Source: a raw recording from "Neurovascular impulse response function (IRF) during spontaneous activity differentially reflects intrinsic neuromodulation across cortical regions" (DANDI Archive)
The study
The authors image the dorsal cortex of awake, head-fixed mice during spontaneous activity and ask whether the coupling between neuronal activity and haemodynamics depends on neuromodulators such as norepinephrine. Pupil, whisking and body movement track arousal.

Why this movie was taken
It is one of many runs, here 60 to 70 min after injection of noradrenergic receptor blockers; the same male Thy1-jRGECO1a mouse (implanted cannula, listed as GRAB_NE) was also recorded before injection. One hemisphere is seen through a cranial window, anterior up, though the picture may be rotated or mirrored. Left: population neuronal calcium (jRGECO1a), black to white -9.8 to +21.2% dF/F. Right: total haemoglobin (blood volume, from reflectance), -2.2 to +2.7 uM. Both show the same field as change from each pixel's clip median, brighter being more. No GRAB signal is shown. The 54 s excerpt has 181 frames, 0.3 s apart; every second haemoglobin frame is interpolated. No stimulus is given. Whisking is raised at about 0-4, 16-26, 28-34 and 48-52 s; pupil goes from 7-9% of eye diameter before 18 s to 17-18% from 32 s. Single cells are not resolved, vessel artefacts can remain, and no motion or bleaching was corrected for this clip. Scale not recorded.

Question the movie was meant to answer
Under noradrenergic blockade, how do spontaneous neuronal calcium and blood volume vary over the cortex, and how are they related?

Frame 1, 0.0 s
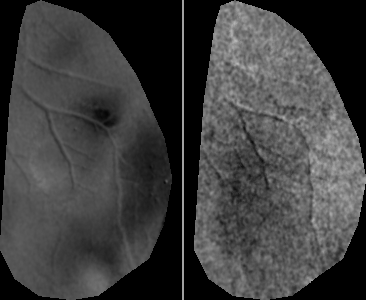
The movie films the dorsal cortex of an awake mouse, with pyramidal neurons carrying jRGECO1a beneath a network of pial vessels. When these neurons fire, calcium entry brightens the sensor, and this pooled signal also includes their dendrites and axons. Active neurons, with interneurons and astrocytes, normally relax arteriolar smooth muscle, so blood volume rises about a second or two later. Norepinephrine from the locus coeruleus rises with arousal, alters neuronal excitability and can constrict arterioles. With its receptors blocked, the run asks how closely blood volume follows neuronal activity as whisking and pupil size change.

At the start the mouse is whisking with a small pupil, yet the cortex shows no widespread activation. Calcium sits near its median over most of the window and is lower in a compact central-lateral focus and a broad lateral territory, probably sensory cortex; small medial and posterior patches are slightly raised. Blood volume has a different map: it is low in medial-posterior tissue and along a branching pial vessel, but higher laterally, where calcium is low. That mismatch could reflect blood lagging activity from before the clip, or separate vascular control; one frame cannot decide. Paired light and dark vessel edges suggest slight brain movement, so tissue between vessels is the safer guide.

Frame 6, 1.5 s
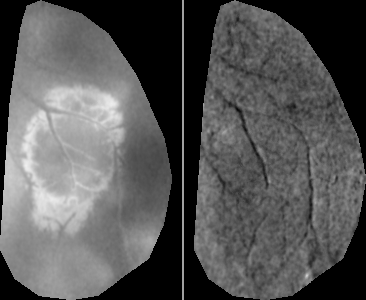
The cortex switches abruptly into a widespread activation while the mouse whisks. Between 0.3 and 0.9 s only a narrow strip beside the quiet lateral territory rises modestly, as the low central-lateral focus fades. Calcium then begins climbing at 1.2 s and jumps by 1.5 s, medially, anteriorly and posteriorly; the lateral territory lags, only returning to its median. So broad, fast recruitment suggests pyramidal neurons sharing a common drive, perhaps thalamic, cholinergic or long-range cortical, that survives noradrenergic blockade. The very bright ring is less trustworthy: its sharp edges trace vessels, and vessels inside turn bright, as camera saturation or nonlinearity could produce, so its dimmer centre need not mean weaker firing.

Blood volume does not rise with calcium. Its lateral excess and medial-posterior deficit have largely evened out, and between 0.6 and 1.2 s it drops sharply in anteromedial tissue and its branching vessels. That drop starts before the calcium jump, so these neurons did not cause it; brief constriction linked to the whisking, or tissue movement, could. A vascular response to the new activity, if coupled, should come within the next seconds.

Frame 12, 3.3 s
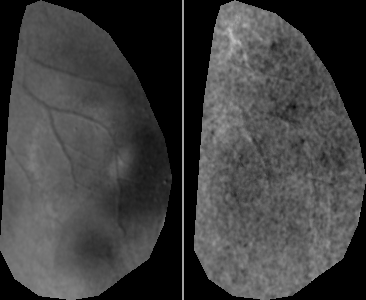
The cortical activation peaks and then collapses within about a second, although whisking stays raised, so calcium does not simply follow whisking from moment to moment. From 1.8 to 2.1 s recruitment spreads into posterior cortex, probably including visual areas. Calcium falls from 2.4 s, first and furthest laterally, while posterior tissue stays high until about 2.7 s. After a brief partial rebound around 3.0 s, the lateral territory and a posterior-lateral focus are low by 3.3 s. This staggered onset and ending suggest a shared drive with regional timing. Its loss, or recruited inhibition, could silence pyramidal neurons this fast. The ring disappears and its vessels turn dark again as the signal falls, supporting the saturation explanation.

Blood volume recovers in anteromedial tissue and its branching vessels from 1.5 s and stands modestly above its median by 2.4 s. Because this reverses a fall that preceded the firing, it is more likely a rebound of vessel tone than a new response to these neurons. Posterior tissue, where calcium peaked strongly, shows only a slight rise so far, so the maps do not match simply. Vessel edges still flicker, probably through motion.

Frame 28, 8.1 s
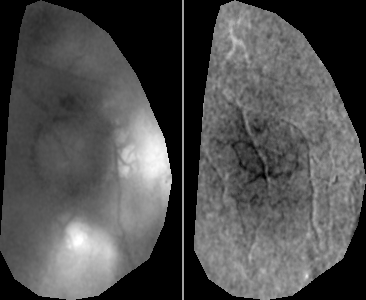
As whisking ends, the cortex moves from broad activation to separate regional bursts, probably a quiet, low-arousal state. The small pupil fits that but is weak evidence, because blocking alpha-1 receptors can itself narrow the pupil (in humans, PMC7938558). The lateral and posterior-lateral territories, which had just gone silent, become the most active: anterolateral and posterolateral foci flash at 3.9 s, join into a lateral band by 4.8 s, then weaken to little by 7.2 s and surge again at 7.8-8.1 s. The posterior patch, probably visual cortex, switches on and off several times, high at 5.7-6.0, 6.6, 7.2-7.5 and 8.1 s and near its median between. This silence-then-burst pattern suggests local networks alternating between recovery and recurrent or thalamic drive. Medial-central calcium falls to a shallow trough near 6.6 s, then partly recovers. The ring reappears there in reverse, so it probably reflects a fixed detector response.

Blood volume falls in that central tissue from about 5.4 s and is still low at 8.1 s, outlasting the calcium trough, as a lagging vascular response or a post-activation undershoot would. Lateral blood volume climbs by about 1 uM between 4 and 8 s, and posterior blood volume by less, so both move in the direction of their bursts but unevenly.

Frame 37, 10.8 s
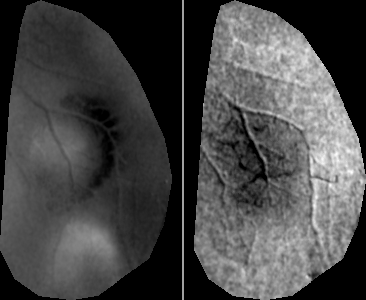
The lateral cortex alternates between firing and silence about once a second, and its blood volume now rises as calcium falls, as a delayed vascular response would. The lateral burst of 8.1 s drops out at 8.7 s, returns at 9.0-9.3 s, is quenched by 9.6 s, fires again within one frame at 9.9 s, then falls to low calcium by 10.8 s. The posterior patch dims with the first pause but stays bright through the 9.6 s silence and weakens only from 10.2 s, so the silencing is partly regional. Such swings resemble slow up-down alternation in quiet or drowsy cortex, probably from recurrent excitation, adaptation and thalamic input, although one sample every 0.3 s could hide a faster rhythm. Medial-central calcium then recovers modestly; the dark rim around it is the suspect ring.

Lateral and anterolateral blood volume climbs from about 9.3 s, one to two seconds after the strong bursts, so the earlier weaker lateral response partly reflected delay. The anterior rise follows only moderate calcium, while the strongly active posterior patch gains less, so local calcium alone does not set the vascular map. Central blood volume remains low despite the calcium recovery, consistent with lag or an undershoot.

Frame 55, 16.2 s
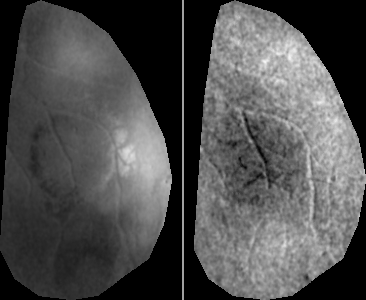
The cortex keeps alternating between regional bursts and near-silence, and the lateral territory fires strongly again just as whisking resumes. Calcium is low almost everywhere at 11.7 s, but the posterior patch, probably visual cortex, then fires strongly at 12.0-12.3 s and again at 13.2 s, each time while lateral cortex is silent. Anterolateral and lateral cortex take the opposite phase, bursting at 12.6 s and, nearer the lateral edge, at 13.5 s. Each region therefore seems to have its own excitatory cycle, or neighbouring regions inhibit each other, rather than all following one clock. Widespread quiet follows, including the posterior patch, from about 14.4 to 15.9 s. By 16.2 s small foci and surrounding lateral tissue are bright, anterior cortex rises modestly and posterior cortex stays low. Whisker-related input could drive this burst, but similar ones occurred without raised whisking, so an internally generated one is equally possible.

Lateral blood volume is highest around 12.6 s, probably still reflecting the earlier bursts, then eases by 16.2 s, too early to answer the new one. Central tissue and its fine branching vessels stay low despite the earlier calcium recovery. About ten seconds is long for simple lag, so sustained vascular tone or the renewed low calcium probably contributes.

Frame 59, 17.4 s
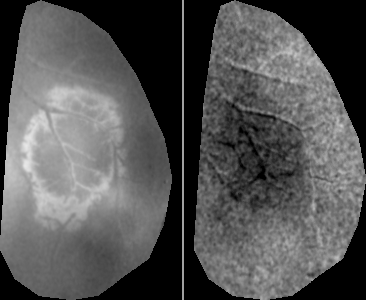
The cortex shifts from a lateral burst to broad medial-central activation within about 1.2 s of renewed whisking, while the pupil is still small. Lateral firing is largely gone by 16.5 s as calcium rises anterolaterally and slightly in posterior cortex. A central-medial focus follows at 16.8 s and a weaker posterolateral band at 17.1 s. By 17.4 s calcium has jumped in one frame across medial and central tissue, while lateral and posterior territories stay comparatively low. This could be a movement-related drive, since body movement is also raised, or activity passing between linked somatosensory and motor networks; both would be operating despite noradrenergic blockade. The ring is again the suspect detector response.

Blood volume falls by about half a micromolar over almost the whole window between 16.2 and 17.4 s: the central deficit deepens, anterior tissue loses its excess, and lateral and posterior tissue drop too. The fall is well under way by 17.1 s, before the calcium jump, and it crosses regions with different firing, so it is not a local response to these neurons. A brief constriction through incompletely blocked or non-noradrenergic signals as the animal moves is possible; pressure changes or tissue movement could also lower it.

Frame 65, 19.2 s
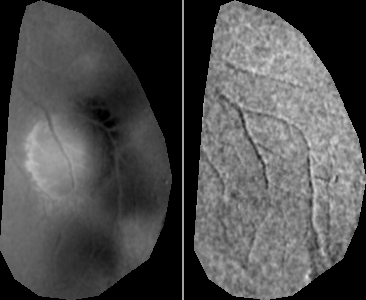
The medial-central activation peaks at 17.7-18.0 s, then contracts toward the midline, while blood volume recovers in the same central tissue. Calcium drops sharply by 18.3 s and more slowly afterwards, leaving a medial remnant at 19.2 s. The anterolateral border falls below its median from 18.6 s although whisking stays raised, so adaptation or recruited inhibition probably ends the firing there. Posterior cortex joins late: a posterior patch rises at 17.7-18.3 s, then goes low by 18.9 s, while a posterolateral focus persists longer. Peak size within the ring remains uncertain because of the detector response.

Blood volume rebounds from its brief widespread fall. Anterior tissue only regains by 18.6 s the level it had at 16.2 s, so that recovery needs no local firing. Central tissue goes further: its deficit, present for over ten seconds, begins to ease at 17.7-18.3 s and has turned into a slight excess by 19.2 s, one to two seconds after calcium rose. This extra central gain fits arteriolar dilation driven by the neurons, persisting under noradrenergic blockade, although release from constriction contributes an unknown part.

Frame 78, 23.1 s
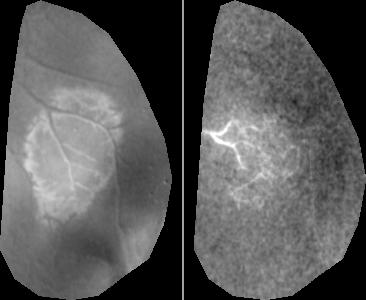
The cortex now shows its clearest vascular response so far: blood volume rises sharply in central tissue after the medial-central activation of 17.4-18 s. A branching pial tree entering from the medial side, low before, emerges faintly by 20.4 s, fills by 21.0 s and is strongest around 21.6-22.2 s; by 23.1 s its fine branches are fading while the trunk stays high. This selective filling suggests arterioles dilating, with trunk and branches opening too close together to tell which leads. The full response takes about four seconds, perhaps prolonged by medial firing that lasts to about 21 s, and persists despite noradrenergic blockade.

Neurons begin another broad event only afterwards: a focus at the lateral border flickers at 20.1 s, a posterior patch fires briefly at 20.7-21.6 s, calcium is near median at 21.9 s, then anterior, medial and central tissue climbs from 22.5 to 23.1 s. This event cannot have caused the filling. Between 21.6 and 22.8 s, as whisking strengthens, blood volume falls over most of the cortex, most in anterior and lateral tissue. The lateral silence at 19.8-21.3 s could contribute, but so wide a fall suggests constriction or pressure changes linked to the movement.

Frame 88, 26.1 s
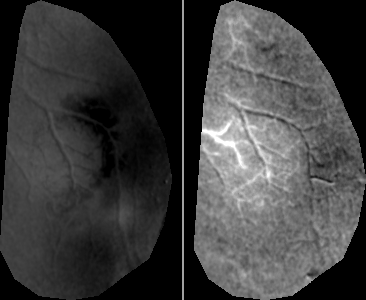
The cortex completes its broad activation and drops into near-silence, while blood volume stays high in central tissue. Calcium peaks around 23.4-23.7 s, when posterior and posterolateral cortex join the medial-central event, then falls from the anterolateral side, leaving a weak central-medial remnant by 24.6 s. A separate burst at 25.2 s runs along the lateral border, shrinks to a posterolateral focus by 25.5 s and is almost gone by 26.1 s, as whisking ends. This sequence suggests that local circuits can still fire briefly as the shared drive fails. The deepest low lies partly on the suspect ring, but lateral calcium is also low outside it.

Central blood volume dips slightly to 23.4 s, then rises again to a peak at 24.3-24.6 s, about a second after the calcium peak, and eases by 26.1 s while the medial pial tree remains filled. The new activation probably renewed dilation before the first response had ended, so the two responses overlap. Anteromedial branches also brighten from 24.0 s, whereas posterior blood volume gains little despite its calcium burst. Paired vessel edges indicate motion, so the broad tissue rise is firmer evidence.

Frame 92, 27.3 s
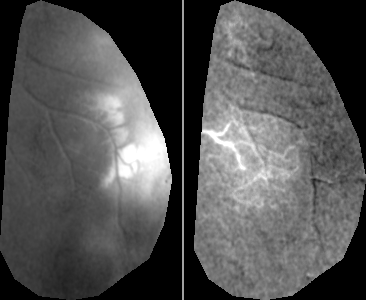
The lateral cortex rebounds from near-silence into a strong burst during a lull in whisking, supporting the idea that these bursts can be generated internally. Calcium rises first in a posterolateral strip at 26.4 s, spreads across the lateral territory by 26.7 s and then strengthens. It reaches the anterolateral border by 27.3 s, while medial cortex stays near its median. This stepwise recruitment over about a second suggests activity passing through recurrent connections or staggered thalamic drive, perhaps after neurons recover from adaptation. A posterior patch fires at 27.0 s and has largely fallen by 27.3 s, so its activity is briefer. The anterolateral foci lie on the suspect ring, but the rise reaching the lateral edge is firmer.

Blood volume still reflects earlier activity: the medial pial tree, fine central branches and anteromedial branches all stay filled. Lateral blood volume remains low beneath the burst. Less than a second after onset, that is too early to call uncoupling; a lateral rise in the next few seconds would test it.

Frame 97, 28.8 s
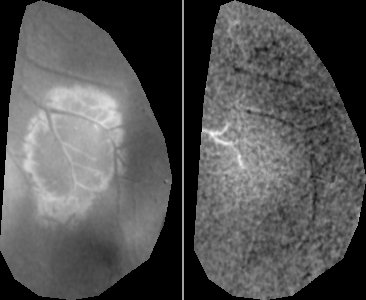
The cortex again passes from a lateral burst to medial-central activation as whisking resumes near 28 s, repeating the order seen at 16.2-17.4 s. The lateral burst shrinks by 27.6 s, and medial and central calcium dips at 27.9 s while the lateral edge stays moderately active. Anterolateral cortex fires at 28.2 s, then activity shifts medially at 28.5 s and strengthens by 28.8 s as lateral calcium falls. The medial rise comes with the return of whisking both times, and earlier lateral bursts without whisking were not followed by one, so movement is the more likely trigger than the burst itself. Neither route requires intact noradrenergic signalling. Posterior cortex is left out so far. The ring exaggerates the central shape, but the medial rise beyond it is firmer.

Blood volume drops almost everywhere between 28.2 and 28.8 s: the medial pial trunk dims, fine central branches fade, and anterior and posterolateral tissue fall too. Such a sudden, shared fall as the animal starts moving is not just an old response waning. It repeats the fall at 16.2-17.4 s and could be brief constriction, a pressure change or tissue movement. No sustained lateral rise has followed the burst, about two seconds after its onset; the burst may have been too brief, this fall may mask a response, or it may still be developing.

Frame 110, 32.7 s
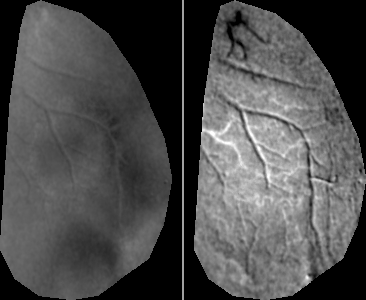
The cortex completes another broad activation and quiets while whisking continues, and blood volume then rises behind it. Posterior and posterolateral cortex, still out at 28.8 s, join by 29.1-29.4 s, so they are recruited late rather than excluded. Calcium collapses anterolaterally first. Posterolateral firing outlasts it, a posterior focus flares again near 32.1 s, and most tissue is quiet by 32.7 s, probably through regional adaptation or inhibition.

The widespread fall in blood volume reaches its lowest at 29.4 s, coinciding with the calcium peak, and reverses within about a second over most of the cortex. That quick rebound is probably a release of tone rather than coupling. Central blood volume then holds and climbs again from 32.4 s, spreading posteriorly along fine branches, about three seconds after the calcium peak; this later rise better fits neurally driven dilation under blockade. Lateral tissue brightens only modestly and too late to assign to the 27 s burst.

An anteromedial pial tree does the opposite. It misses the rebound, is darker than its surroundings from 30.0 s and darkens strongly after 31.2 s. It stays dark at 32.1 s, when motion edges are weak, so it is probably constricting as whisking continues and the pupil enlarges, through residual noradrenergic or other vasoconstrictor signals.

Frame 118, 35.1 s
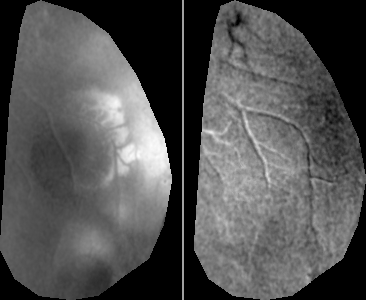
The lateral cortex swings from near-silence at 33.0 s into repeated bursts, now with a pupil about twice its starting size, so the earlier link between this pattern and low arousal looks too simple. The pupil is nevertheless still far below the roughly 45% of eye diameter recorded in this mouse before injection. Calcium rises in lateral and posterolateral tissue by 33.3 s, drops back at 34.2 s and surges again by 34.8 s. Neighbouring anterolateral cortex is silent during both bursts, then switches to strong activity within one frame at 35.1 s, as posterolateral calcium falls and a posterior patch rises. Recurrent excitation and release from inhibition could pass firing forward like this. The sharp anterolateral foci lie on the suspect ring, but the bright lateral edge is firmer.

Central blood volume holds until about 33.9 s, then fine branches fade as the earlier response wanes. Lateral and anterolateral blood volume falls despite the new bursts, probably reflecting the preceding silence, though constriction could add to it. The anteromedial tree begins to recover by 34.8-35.1 s, so its probable constriction is easing although the pupil stays large.

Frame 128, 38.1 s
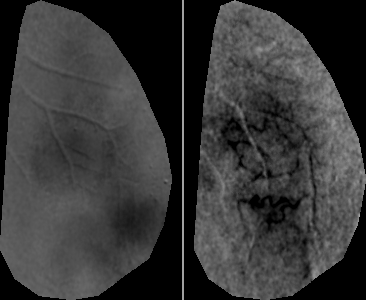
With whisking over but the pupil still near its clip maximum, the lateral cortex fires in repeated bursts: calcium is high at 35.1-35.4, 36.0-36.3, 36.9-37.2 and 37.8 s and drops sharply between them, a cycle of about 0.9 s. This rhythm, without raised whisking, again favours local recurrent or thalamic drive with adaptation. Medial calcium stays flat throughout, so these bursts do not by themselves recruit medial cortex. The posterior patch is bright at 36.6 and 37.5 s, as lateral firing is low or fading, so the regions are partly out of phase. By 38.1 s nearly all tissue is quiet, lowest posterolaterally. The sharp anterolateral foci overlap the suspect ring, but lateral tissue beyond it pulses too.

Blood volume begins to recover along the lateral edge from about 36.6 s, one to two seconds after the bursts began; repeated bursts may summate where the single one at 27 s did not. Anterolateral tissue, also bursting, keeps falling until 37.8 s and anterior tissue is not yet raised, so the vascular map still differs from the firing. Central tissue has been losing volume since 33.9 s and empties below its median from 36.6 s, when its winding pial branches darken, probably arterioles narrowing after weak central activity. Constriction linked to arousal, or blood redistribution, could contribute.

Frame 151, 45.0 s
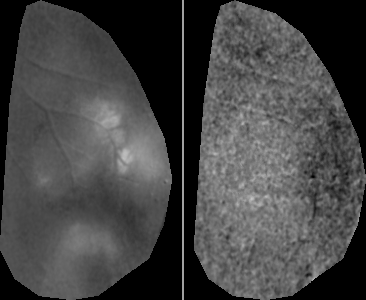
After a last weaker anterolateral burst at 38.4 s, the lateral cortex falls into its longest silence yet, and its blood volume follows. Without raised whisking, low calcium spreads from the posterolateral focus across the lateral territory by 39.9-40.5 s and lasts about three seconds, to 42.9 s, longer than the pause at 19.5-21.3 s and the one-second pauses. Withdrawn thalamic drive or sustained inhibition could do this. Firing returns region by region: a focus just medial to the silent territory at 42.6 s, posterior and medial-central cortex at 43.8 s, then lateral cortex at 45.0 s, as a posterior arc persists. The anterolateral foci overlap the suspect ring.

Lateral and anterior edge blood volume rises above its median from 38.4 s, three to four seconds after the bursts began, is highest around 39-41.4 s, then reverses laterally by 43.8 s, plausibly a similar lag behind the silence. It stays low under the new burst, which is too recent to answer. Central tissue is emptiest at 40.8 s. Its dark winding loops begin to lighten from about 39.6 s and fade abruptly by 41.4 s, when blood volume steps up over most of the cortex, but central tissue returns to its median only at about 44.4 s. This refilling starts before the clear central activation, so relaxing tone, pressure or redistribution of blood probably contributes.

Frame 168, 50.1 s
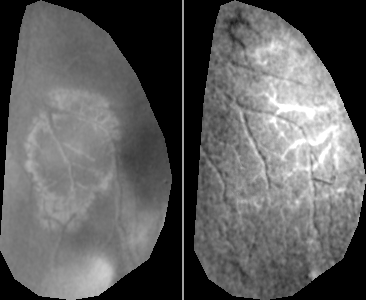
The lateral cortex fires a train of strong bursts here, and the blood volume beneath it answers with the clearest lateral response so far. After an uneven start, calcium jumps within one frame at 46.5 s along the lateral edge, anterior cortex and the posterior patch. It stays raised at 46.8-47.1 s, peaks again at 47.4 s across lateral and posterolateral tissue, returns more weakly and anteriorly at 48.3 s and collapses by 48.9 s. Single bursts are no larger than those at 27.3 or 36.3 s, so repetition rather than size sets this train apart. Medial-central activation follows at 49.8-50.1 s with a posterior patch, again once whisking has resumed; the ring remains suspect.

Lateral blood volume is still low at 46.2-46.8 s, nears its median at 47.4 s, rises by 48.3 s and fills short branching pial vessels strongly by 50.1 s, when local calcium is already low. Nearby dark trunks show only motion edges, so the filling vessels are probably dilating arterioles and the trunks veins. Onset within about a second and a peak three to four seconds after the first burst support neurally driven dilation under blockade, larger than after the brief 27 s burst. An anteromedial tree begins to darken at 50.1 s, probably constricting after whisking resumes, so vascular control still differs between regions.

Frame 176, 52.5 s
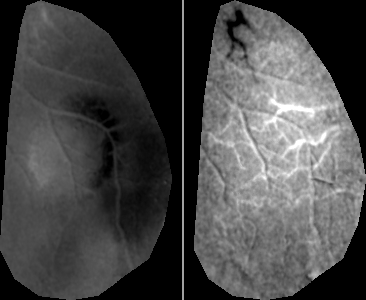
The cortex completes the medial-central activation and quiets from lateral to medial, while dilation moves into the central vessels behind it. Calcium peaks around 50.4-51.0 s, collapses anterolaterally by 51.6 s and leaves only a weak medial remnant at 52.5 s. Posterior and posterolateral firing outlasts the anterolateral collapse, then fades by 52.2 s. The order matches earlier events and again suggests regional adaptation or inhibition; the darkest arc follows the suspect ring, but lateral calcium beyond it is low too.

Lateral arterioles stay filled, though the surrounding tissue excess fades as their burst recedes. Fine medial and central branches emerge by 52.5 s, about two seconds after the calcium peak, again fitting neurally driven dilation under blockade. Unlike the bouts near 17 and 29 s, this one, with little body movement, brings no widespread fall in blood volume.

The anteromedial tree instead darkens sharply by 51.0 s and stays dark. It also looks brighter in the calcium map, as less haemoglobin absorption would produce, supporting real constriction. As near 31.5 s, this comes within a few seconds of whisking resuming, suggesting an arousal-linked signal, residual noradrenergic or otherwise.

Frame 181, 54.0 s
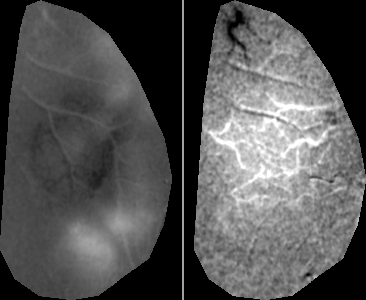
The cortex leaves its silence through a lateral burst that moves backward just as whisking ends, while dilation in the medial-central vessels matures. Lateral calcium stirs at 52.8 s, drops again as a posterior patch fires at 53.1 s, then jumps at 53.4 s. Activity extends posterolaterally by 53.7 s and occupies posterolateral and posterior cortex by 54.0 s, when lateral firing has collapsed. Spread through linked sensory areas or staggered thalamic drive could do this; the sharpest lateral foci overlap the suspect ring.

A medial pial tree and central branches fill strongly by 53.4-54.0 s, about three seconds after the medial-central calcium peak, while both lateral arterioles dim only slightly. Posterior blood volume stays modest, too soon to answer the new firing. The anteromedial tree remains dark, though its finest branches fade, so its probable constriction is easing only slightly.

Across the clip, blood volume often follows regional calcium by two to four seconds under blockade, but unevenly, with shared rises and falls on top. This clip alone cannot show norepinephrine's contribution.

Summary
Pyramidal neurons fire in regional bursts, and the active tissue can dilate arterioles, so blood volume follows later. Under noradrenergic blockade two kinds of calcium activity alternate. Broad medial-central events (peaks near 2, 18, 23.5, 29.5 and 50.7 s) all fall within bouts of raised whisking. Lateral and posterior bursts, often about a second apart and partly out of phase, occur mostly without raised whisking and at both pupil sizes, so internal recurrent or thalamic drive is plausible.

Blood volume changed more slowly. Central tissue, low at 16.2 s, filled through a medial pial tree by 21-22.5 s and stayed high at 26.1 s. It was emptiest near 40.8 s after weak central activity, while lateral blood volume rose after repeated bursts. Lateral arterioles filled by 50.1 s, three to four seconds after a burst train began at 46.5 s, and medial-central branches filled by 54.0 s. Blood volume also fell by about 0.5 uM almost everywhere at 16.2-17.4 and 28.2-29.4 s, as body movement began. An anteromedial tree darkened near 31.5 and 51 s, probably constricting.

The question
This movie answers it partly. Calcium varied regionally within a second or less. Blood volume followed local calcium best at 3.6 s (mean r about 0.25, modest but above time-shifted controls), with 2.4 s centrally and 3.3 s laterally. So some neurovascular coupling persists under blockade. It is uneven: anterior, anterolateral and posterolateral coupling was weak (r about 0.2 at most, negative anteriorly), the 27 s lateral burst had no clear response, and central refilling by 41.4 s preceded clear local activation. The calcium ring is unreliable. In the pre-injection clip of this mouse the best lag was 0.6 s (r 0.43), and in the next blockade run 3.6-3.9 s. That fits slower coupling without noradrenergic signalling, but the untreated mouse was also far more aroused and mobile, so one clip each cannot separate the drug from brain state.

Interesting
1. Medial-central calcium follows whisking (r 0.83 across 2 s bins), whereas lateral calcium does not (r -0.19). Small facial and body movements are known to come with strong motor-cortex activation (PMC8802326), and here that link survives the blockers. Three of five medial events followed a lateral burst, but the bursts at 5-10 and 35-38 s led to none, so lateral-to-medial spread is doubtful. Confidence is fairly high for the whisking link in this clip and low for its cause. Align many bouts to whisking onset, with lateral cortex or thalamus silenced.

2. Blood volume falls over most of the cortex as the mouse starts moving, then rebounds within one to two seconds. A weaker fall came at 21.6-22.8 s, and none in the 48-52 s bout with little body movement. Global haemodynamic fluctuations linked to arousal are known in mouse cortex (PMC4922613), but pressure changes or tissue motion could also do this. Confidence is high that the falls are widespread, low for constriction. Measure arteriole and vein diameters by two-photon imaging through movement onset.

3. The anteromedial tree stays dark for seconds after two whisking bouts while central arterioles dilate, and also darkens after whisking late in the next blockade run. It did not do so after the 16-26 s bout. This could be arousal-linked constriction through residual noradrenergic or other signals. Confidence is moderate for constriction and low for the link. Image its smooth-muscle calcium across bouts with varied blocker doses.

